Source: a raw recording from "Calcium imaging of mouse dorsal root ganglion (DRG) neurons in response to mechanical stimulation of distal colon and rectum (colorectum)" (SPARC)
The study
The authors remove mouse colorectum with its spinal nerves and T12 to S1 dorsal root ganglia (DRG), keep them in 32–34°C Krebs solution, stimulate the colorectum mechanically and then chemically, and image the ganglia to characterise colorectal afferents and locate them among the DRG.

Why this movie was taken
It is one of many recordings collected across mice, ganglia and stimuli, not chosen for what it shows. This is the L6 DRG of a male mouse, 13.5 weeks, saline group. The stimulus, read from the file name, is probably graded colorectal distension (15 to 60 mmHg); onset times are not recorded. VGLUT2 sensory neurons express GCaMP6f (brighter when calcium rises); only a small share of a ganglion's neurons serve the colon. Top: widefield fluorescence, reduced in size. Bottom: same field, aligned, each spot's rise over baseline relative to its surroundings (black none, white 6%), lightly smoothed; it hides field-wide changes, and focus shifts, movement or debris can light it up. Rings or crescents during shifts are probably dust. One frame in 10 of 1800 is kept (180), so brief events can be missed. No time stamps (complete recordings last about 30 to 35 s); scale not recorded.

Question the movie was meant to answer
Do any neurons in this ganglion change their calcium signal during the recording, and if so which, when and how?

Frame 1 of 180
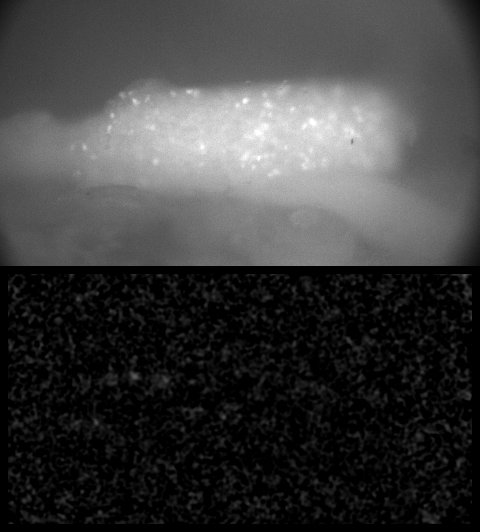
This is an L6 dorsal root ganglion, a body of sensory neuron somata lying between nerve and root tissue that runs out of both ends. Each pseudounipolar neuron sends one axon branch to a peripheral target and another to the spinal cord. When distension stretches the colorectal wall, mechanosensitive endings depolarise and fire. Spikes that reach the soma open voltage-gated calcium channels, and GCaMP6f should brighten there within a fraction of a second, then fade over a second or so as calcium is cleared. Colonic afferents are few, and at L6 many neighbours serve other pelvic organs, skin or muscle, so a true response should be sparse, confined to single somata and probably graded with pressure.

At this moment the ganglion appears quiet. Several dozen somata stand out over a diffuse glow from deeper, out-of-focus neurons, but their steady brightness probably reflects differences in reporter level, resting calcium, depth or cell health, and does not show firing. The rise-over-baseline map is almost all noise. Its few faint patches, near the bright cells at the tapering end of the ganglion, are too weak to call activity and could come from slight movement or focus offset. No neuron is convincingly active yet.

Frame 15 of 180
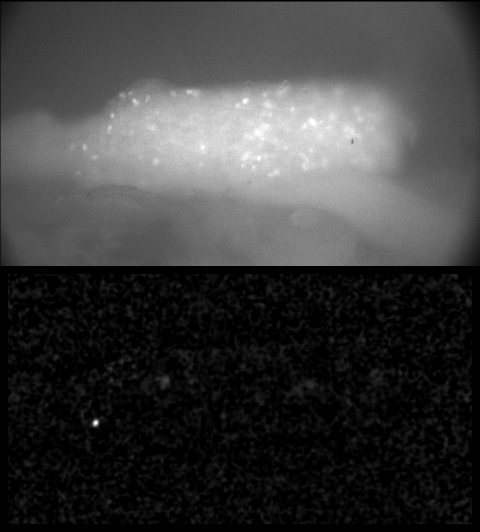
One neuron has become active: a single soma near the lower edge of the ganglion's tapering end is loading with calcium. Its GCaMP6f signal is barely above noise at frame 10, clear by frame 13 and near the top of the map's scale now, and the same cell, dim at the start, stands out in the raw fluorescence. If this is a complete recording, the climb has taken roughly a second. That is slow for one spike and fits repeated spikes, each adding calcium before the last is cleared.

Neighbouring somata do not rise with it, and the change stays cell-sized, which argues against movement or a focus shift. The cell could be a colonic afferent recruited by distension, but with no onset time, spontaneous firing or input from another target remains possible. The weak patches elsewhere linger or fade without building, so they still do not count as responses.

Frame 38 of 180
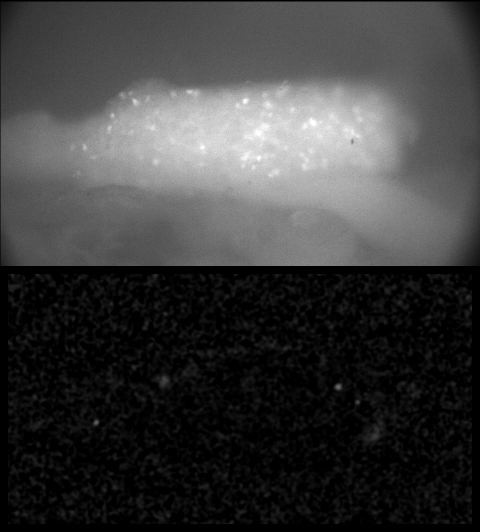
The first neuron's calcium load is clearing. Its soma stays high until about frame 23, then fades, and by frame 38 it keeps about a third of its peak. In a complete recording that decline takes 2 to 3 seconds, longer than the 1 to 2 seconds GCaMP6f usually needs to recover in these somata [PMC6513768], so firing probably slowed before it stopped. Without a pressure record, adaptation to a held stretch and the end of a spontaneous burst look the same.

Two other signals begin before the first has gone. A compact soma in the blunt half rises weakly from about frame 24, holds near 1% for about two seconds, and brightens towards frame 38, with a weaker spot beside it. Near the lower edge of the same end, a blurred signal appears by frame 27, peaks around frame 30 and wanes. Its spread suggests a neuron below the focal plane, its light scattered by overlying tissue, though local movement remains possible. The three overlap but follow different courses, so one stimulus reaching endings of different threshold is as possible as separate inputs. Brief mid-ganglion flickers remain unconvincing.

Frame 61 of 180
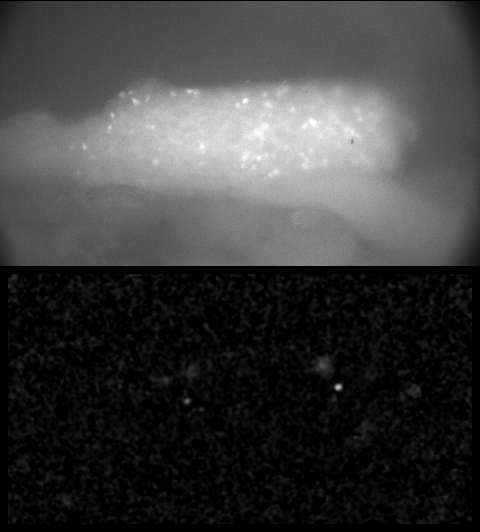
The compact blunt-half soma is active a second time, and more strongly. Its first rise, which lasted over two seconds in a complete recording, collapses between frames 39 and 42, just as the ganglion slips back from a very slight displacement held since about frame 10. The cell stays silent through frame 49, loads again from about frame 51, dips briefly near frame 58 and at frame 61 is about twice as bright as at frame 38. A weak, late response followed by a stronger one fits a stretch-sensitive ending meeting a higher pressure, although spontaneous bursting could look similar.

The first neuron fades to a trace by frame 46 and does not join this second activation, which would be odd for a pressure-sensing ending under a stronger stretch. From frame 51 a small soma near mid-ganglion also brightens and holds, and a blurred patch builds beside the blunt-half cell, probably a deeper neuron. Their shared onset after a lull makes a common stimulus likely. A slight displacement returns around frame 48, but the mid-ganglion soma stayed dark during the earlier one, so movement explains it poorly; the diffuse patch is less certain. The blurred lower-edge signal fades and only weakly returns, so it remains doubtful.

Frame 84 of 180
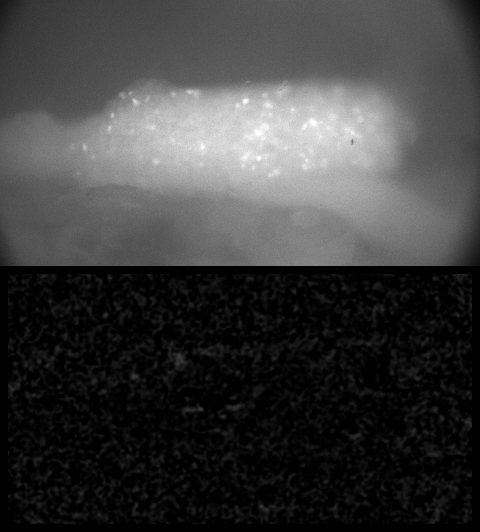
The blunt-half neuron has held a high calcium load, then stopped. Its soma brightens further by frame 65, stays at or near the top of the map through frame 77, is clearly falling at frame 80 and is lost in noise at frame 84. In a complete recording this second episode holds for about five seconds from frame 51, close to the 5-second pressure steps of a published version of this preparation [PMC6513768]. Holding calcium up that long requires continued firing, probably from a slowly adapting ending or a long burst. The fall, within about a second, is faster than the first neuron's and suggests firing ended abruptly.

The mid-ganglion soma and the blurred patch hold more weakly, begin to fall within a few frames of it and are also gone by frame 84. A near-common end after a near-common start supports the release of a pressure step. It also comes 39 frames, about seven seconds, after the blunt-half neuron's earlier abrupt stop, a spacing worth checking against later bursts. Thin streaks in the map by frame 84 hint at slight movement, but the signals had already begun to fall.

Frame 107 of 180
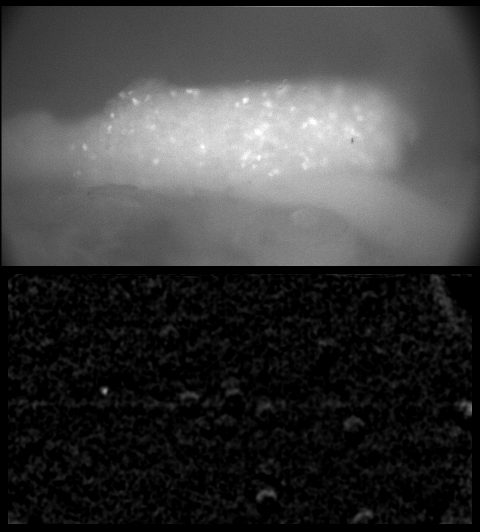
A different neuron is now active, at the sloping margin of the ganglion's tapering end. Its signal is absent at frame 84, emerges at frame 88 and stays compact and fixed through frame 107, where it is strongest. In a complete recording that is over three seconds of raised calcium, most easily explained by sustained firing, though the change is hard to see in raw fluorescence. It begins after the blunt-end neuron has stopped, so the two do not simply follow one pressure step. The new cell could have a higher threshold, respond to unloading, serve another target or fire spontaneously.

A blurred patch in the blunt half builds at frames 95 to 103 and is lost by frame 107, too weak to separate a deep neuron from focus drift. By frame 107 the preparation has shifted, and the crescents that appear are probably dust, not neurons. The new neuron was active before this shift and keeps its place through it, so movement is an unlikely cause.

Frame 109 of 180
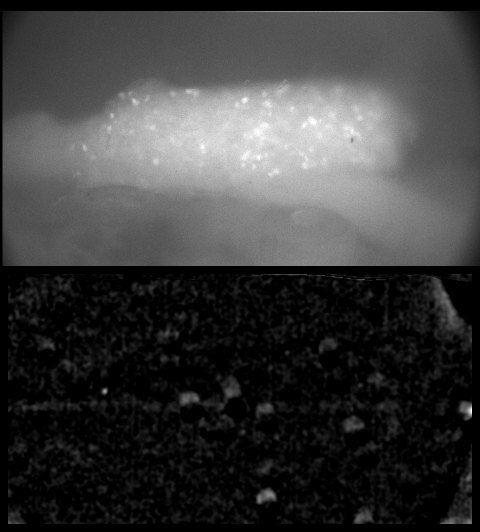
The margin neuron at the tapering end still holds raised calcium, and no other soma convincingly joins it. Its signal stays in place and at the same strength through frame 109, so over these roughly 0.4 seconds, in a complete recording, spikes are probably still replacing the calcium being cleared.

The ganglion itself is being displaced further. The patches that strengthen together have matching dark areas beside them, and several lie outside the ganglion, which supports dust rather than neurons. A patch of this kind over the ganglion could still hide a weak response. The movement could be a pull transmitted along the attached nerves as the colorectum distends or contracts, or simply bath flow or handling. Without a pressure record, it cannot be used to time a stimulus.

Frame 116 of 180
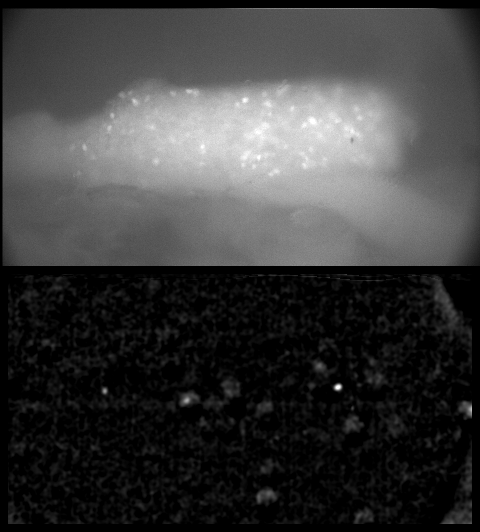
The blunt-half neuron is loading rapidly with calcium again. Its GCaMP6f signal is absent at frame 110, barely visible at frame 111, clear by frame 113 and near the top of the map at frame 116, where it also stands out in the raw fluorescence. The soma is in the same place as the one that fired from frame 51. A climb of about a second, in a complete recording, fits repeated spikes. The ganglion stays displaced by a nearly constant amount from frame 111 to frame 115 while the soma climbs, so movement does not explain it, and the burst begins while the pull is held.

A blurred patch beside it strengthens over the same interval, and a compact spot grows within a mid-ganglion crescent where the small soma was active before. This resembles the grouping from frame 51 and could mean shared drive, but the crescents keep both doubtful. The margin neuron holds its signal essentially unchanged throughout, so it was active well before the new burst and does not follow the same time course, again arguing against one common response to pressure.

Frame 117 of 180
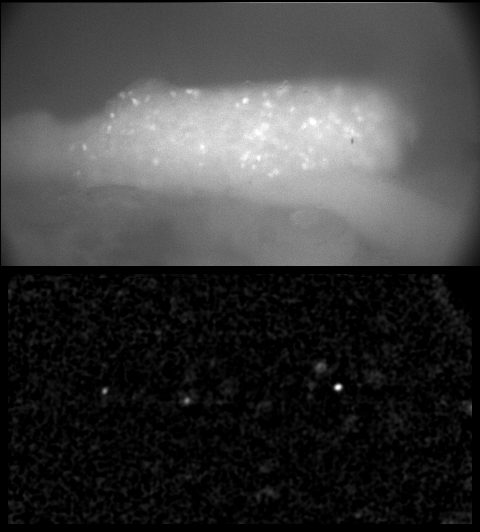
The same few neurons keep their calcium raised while the ganglion settles back toward its earlier position. Over about 0.2 seconds, in a complete recording, the dust-like crescents nearly vanish, yet the blunt-half soma stays near the top of the map. Its firing has therefore probably continued, although so short an interval could also fall within the slow decay of calcium already loaded.

The return also separates cells from artefact. The mid-ganglion spot stays compact after the crescent around it has gone, and the blurred patch beside the blunt-half soma persists. I doubted both at frame 116, but they are now more likely to be neurons, the patch perhaps a deeper one, though a small residual focus change could still feed the patch. If so, the grouping from frame 51 is repeating, which favours a shared drive such as another distension step.

The margin neuron keeps its signal without clear decline, so its activity overlaps theirs.

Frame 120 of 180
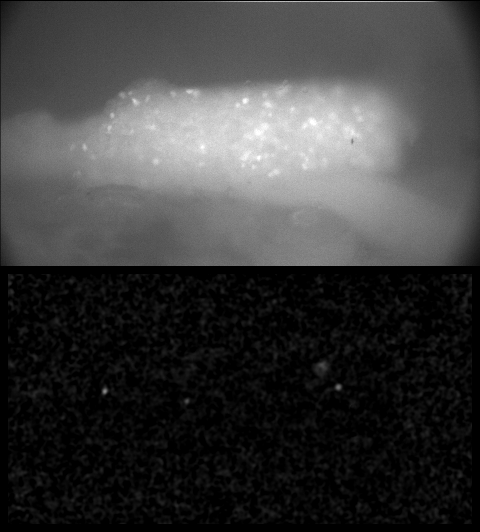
The blunt-half neuron has probably stopped firing and is clearing its calcium. Its compact GCaMP6f signal falls at each step from near the top of the map at frame 117 to less than about half that by frame 120. In a complete recording that takes about half a second, a rate that fits calcium removal and indicator decay with little new spiking. My suggestion at frame 117 that firing continued now looks doubtful. This burst is much shorter than the five-second episode from frame 53, so if it is the same neuron, its drive was briefer this time.

The mid-ganglion spot fades alongside it, which supports linked activity, although fading dust may contribute. The blurred patch persists, perhaps a deeper neuron still firing or clearing calcium more slowly. The margin neuron holds its signal while the other two fall, so it probably has a separate drive. With the crescents gone, movement is a less likely cause of these selective changes.

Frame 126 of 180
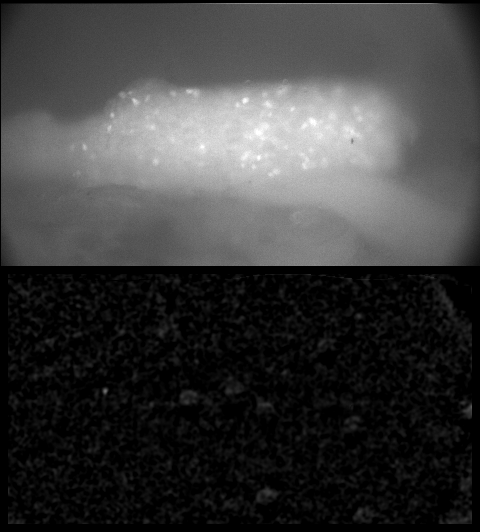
The blunt-half neuron has finished clearing its calcium, and the cells grouped with it have gone quiet too. Its soma is down to noise by about frame 123, about a second after frame 117 in a complete recording, which supports an abrupt stop in firing. The mid-ganglion spot and the blurred patch sink to traces by about frame 124. This common end follows directly on the ganglion's slip back at frames 116 to 117. It also comes 39 frames, about seven seconds, after the common end near frame 78, which itself came 39 frames after the blunt-half neuron's first stop. Such regular stops are hard to get from spontaneous bursting and favour timed pressure steps being released, though no pressure was recorded.

The margin neuron alone keeps raised calcium, now weaker: it loses about a quarter of its signal between frames 120 and 123, then holds. It has been raised for about seven seconds since frame 88, so firing has probably been prolonged and has slowed. The drop comes before the new displacement, so movement did not cause it. At frame 126 the ganglion shifts again and faint dust-like crescents return. I would not count these as new responses.

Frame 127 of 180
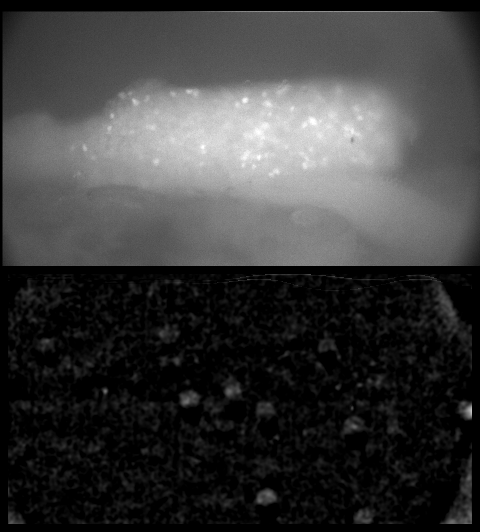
No neuron convincingly joins or leaves the active set over this interval, about 0.2 seconds in a complete recording. The margin neuron still shows a small, fixed signal at nearly its strength of frame 126, so it is probably firing slowly or clearing calcium slowly.

The ganglion is being displaced again, and more strongly. Broad patches brighten together, several with dark areas beside them and some well outside the ganglion, so they are probably dust rather than neurons. One lies over the blunt half, where it could mask a weak response; tiny points nearby, including a faint one at the blunt-half neuron's place, are too weak and new to count as somata firing.

This second displacement follows the one around frame 107 by roughly 3.5 seconds. Repeated tugging through the attached nerves, from colorectal contraction or distension, is possible, but so are handling and bath flow. In the earlier shift the blunt-half neuron loaded while the displacement was held and stopped once it eased, so whether it does the same now would be a useful comparison.

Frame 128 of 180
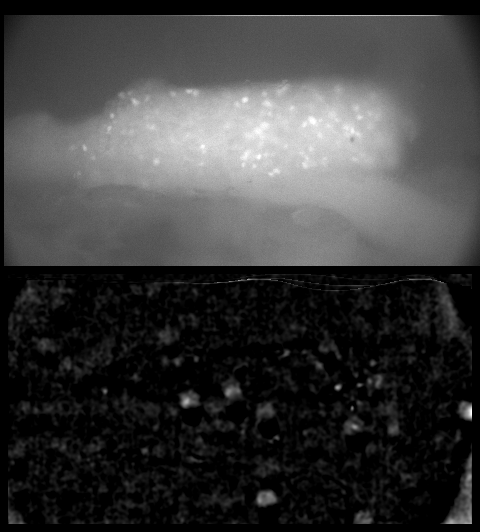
The blunt-half neuron may be starting to fire again. A spot at the place of its soma was faint at frame 127 and is more than twice as strong now, about 0.2 seconds later in a complete recording. GCaMP6f could rise that fast with a few spikes. Several other small points and short streaks strengthen around it in the same step, many of them among somata that were already bright. For these, so tight a rise during displacement is more simply explained if the blunt half is tilting or stretching, because it moves slightly out of register while the tapering half does not. The blunt-half neuron is not a bright cell at rest, so misalignment should light it less, but movement could still contribute.

The dust-like patches remain strong with their dark partners, which supports continued displacement. The margin neuron keeps its small, fixed remnant of raised calcium, with no clear further decline. If the compact spot outlasts the shift, firing becomes more likely; if it fades with its neighbours, movement does.

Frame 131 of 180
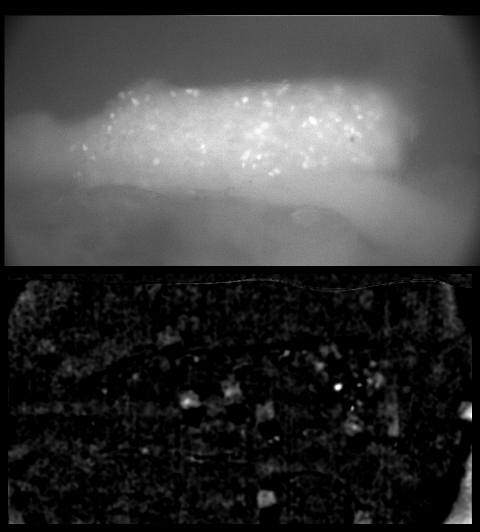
The blunt-half neuron is now loading with calcium. The spot I flagged at frame 128 brightens at each step and is near the top of the map by frames 130 to 131, a climb of about half a second in a complete recording, which fits several closely spaced spikes. The ganglion is held at a nearly steady displacement meanwhile, and although the small points around it also strengthen somewhat, none approaches this soma. That selectivity, at the place of a cell that has fired before, makes firing the best explanation, though movement may have contributed to its first appearance.

Like the burst around frame 116, this one builds while the ganglion is displaced, and it starts within a frame or two of the shift. Distension could both pull the nerves and drive the ending, but a spontaneous burst remains possible. The margin neuron's remnant weakens slightly but stays above noise, so it has not clearly finished its own response.

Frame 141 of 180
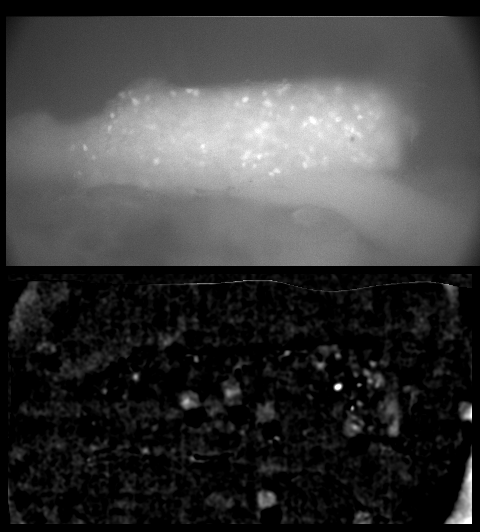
The blunt-half neuron is still firing, as far as its calcium shows. Its soma stays at the top of the map throughout, and in the raw fluorescence it holds about the level of frame 131. In a complete recording that is nearly two seconds at high calcium, whereas after frame 117 the same signal was more than halved in about half a second, so spikes must keep replacing the calcium being cleared. The map's ceiling hides changes in rate, but the level raw signal suggests fairly steady firing. This burst already outlasts the one around frame 116, which suggests stronger or longer drive, though a spontaneous burst could do the same.

A small spot on the tapering end's sloping margin has been strengthening slowly since about frame 124. It lies further from the tip than the margin neuron, which keeps its own weak, separate signal, so it is a different cell, perhaps beginning to fire, but it is still modest. The dust-like patches and nearby points change little, so the ganglion remains displaced, and the contribution of that shift to the weaker signals is still unresolved.

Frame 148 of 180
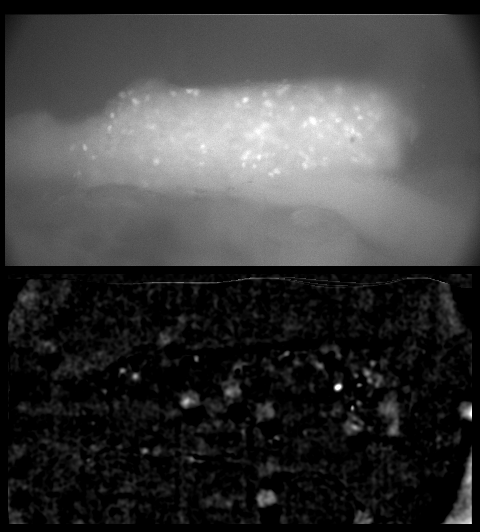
The blunt-half neuron keeps firing, as far as its calcium shows. Its soma remains at the top of the map throughout, and in the raw fluorescence it becomes somewhat brighter than at frame 141. In a complete recording calcium has been high for about three seconds since frame 131. With clearance earlier taking about a second, spikes must still be arriving, which fits a slowly adapting ending under held stretch or a long spontaneous burst.

At the tapering end's sloping margin, the small spot I noted at frame 141 persists, and from frame 147 a second compact spot appears beside it. Neither lies on a soma that was bright at rest, and this half of the ganglion stays well aligned during the shift, so misalignment explains them poorly; two neighbouring neurons may be starting to fire. Both are distinct from the earlier margin neuron, which lies nearer the tip and still shows a weak remnant. The dust-like patches and blunt-half points barely change, so a new shift is not obvious; further growth of the newer spot would favour firing.

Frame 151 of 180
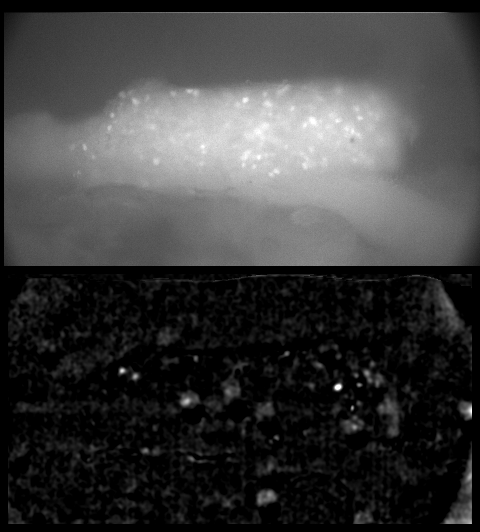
Another neuron is now probably firing alongside the blunt-half cell. Of the two new spots at the sloping margin, the one nearer the tapering tip, the fainter at frame 148, brightens at each step and by frame 151 outshines its neighbour, which hardly changes. In a complete recording that takes about half a second, consistent with a few spikes adding calcium faster than it is cleared. The rise stays within one soma while the dust-like patches hold or weaken slightly. A growing displacement therefore explains it poorly, although focus could still affect so modest a signal. I will call it the late cell, because the earlier margin neuron is a different soma nearer the tip, now almost quiet. The steady neighbour remains uncertain.

The blunt-half neuron stays at the top of the map, so its firing has probably continued and now overlaps the late cell's. The late cell's rise comes well over three seconds after that burst began, as a higher-threshold or slowly recruited ending might under the same stretch, but an independent burst is equally possible.

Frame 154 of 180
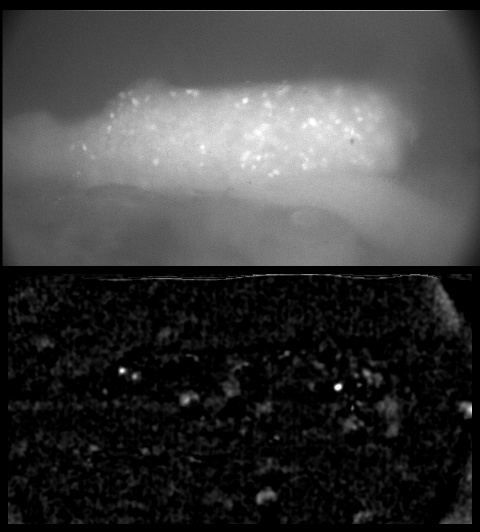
The blunt-half neuron and the late cell on the sloping margin both keep their calcium raised while the ganglion begins to settle. Over about half a second, in a complete recording, the dust-like patches and the small points around the blunt-half cell weaken, yet that soma stays at the top of the map. The late cell levels off through frames 152 and 153, then rises again at frame 154. Their persistence favours firing over displacement in both. A short plateau followed by a further rise suggests spikes arriving in groups rather than at a fixed rate.

The blunt-half burst has kept calcium high for over four seconds, approaching the long episode from frame 51, so its drive is probably similarly sustained. The late cell's fainter neighbour dims slightly along with the movement-linked points, so it is less likely to be a separate responder. No new neuron joins.

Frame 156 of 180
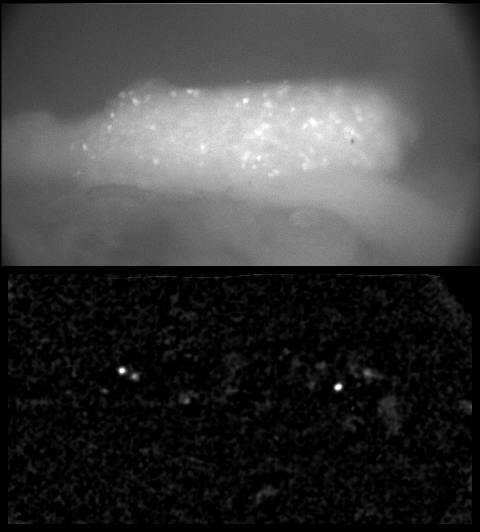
The blunt-half neuron and the late cell on the sloping margin still hold raised calcium as the ganglion settles back, which makes firing the best explanation for both. Over about 0.4 seconds, in a complete recording, most dust-like patches fade towards noise, yet the blunt-half soma stays at the top of the map and the late cell reaches it. The late cell was therefore still taking in calcium as the shift ended. The blunt-half soma, in the raw fluorescence, stops rising at about frame 155, so its firing may be about to slow behind the map's ceiling.

The late cell's fainter neighbour also keeps its signal, so I dismissed it too readily: it may be a weakly active neuron, though residual misalignment remains possible.

In mid-ganglion a small, faint spot remains as its patch shrinks, and a blurred signal persists beside the blunt-half soma. The same pair outlasted the crescents at frame 117, which suggests that the group is active again. The mid-ganglion spot is the stronger case, because it stays compact.

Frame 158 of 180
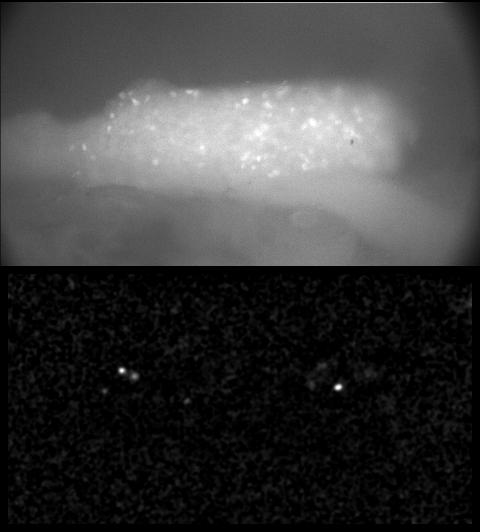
The blunt-half neuron and the late cell have probably stopped firing, and their calcium is beginning to clear now that the ganglion has almost settled. Over about 0.4 seconds, in a complete recording, the dust-like patches sink almost to noise. The blunt-half soma still looks near the top of the map, but only because the map has a ceiling: its raw fluorescence, highest around frame 155, has lost over a third of its rise by frame 158. The late cell also weakens in both. Both signals outlasted most of the displacement, so displacement is no longer a good explanation for either, and their decline together as it ends resembles the stop after frame 117.

The late cell's fainter neighbour holds through the settling, which strengthens the case for a second, weakly active neuron. The mid-ganglion spot stays compact and faint after its patch has gone, as it did at frame 117, so firing there is plausible. The blurred signal on the blunt-end side of the bright soma fades with the dust; fainter haze on the other side remains unresolved.

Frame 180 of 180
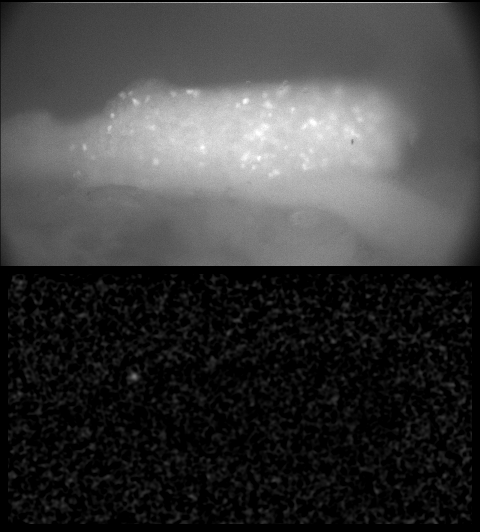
The blunt-half neuron and the late cell on the sloping margin clear their calcium together. Both fall steeply between frames 158 and 162, leave only traces at frame 165 and are almost gone by frame 169, under two seconds in a complete recording. The mid-ganglion spot is lost over the same few frames. This common end follows the ganglion's settling, as it did around frame 117. The blunt-half neuron's four stops, near frames 39, 78, 117 and 156, are spaced about 39 frames or seven seconds apart. That regularity favours a timed drive, most simply four distension steps, and makes spontaneous bursting unlikely. The late cell may therefore be a late-recruited afferent, but without a pressure record this is unproven.

The late cell's fainter neighbour keeps a compact, moderate signal to the last frame, about four seconds after the others began to fall and with the ganglion back in place. It is probably a separate active neuron, distinct from the earlier margin neuron, whose own weak remnant lasts to about frame 170. Continued slow firing with its own drive fits best, though very slow calcium clearance or slow drift in focus remains possible. Activity thus stays sparse and differs between cells.

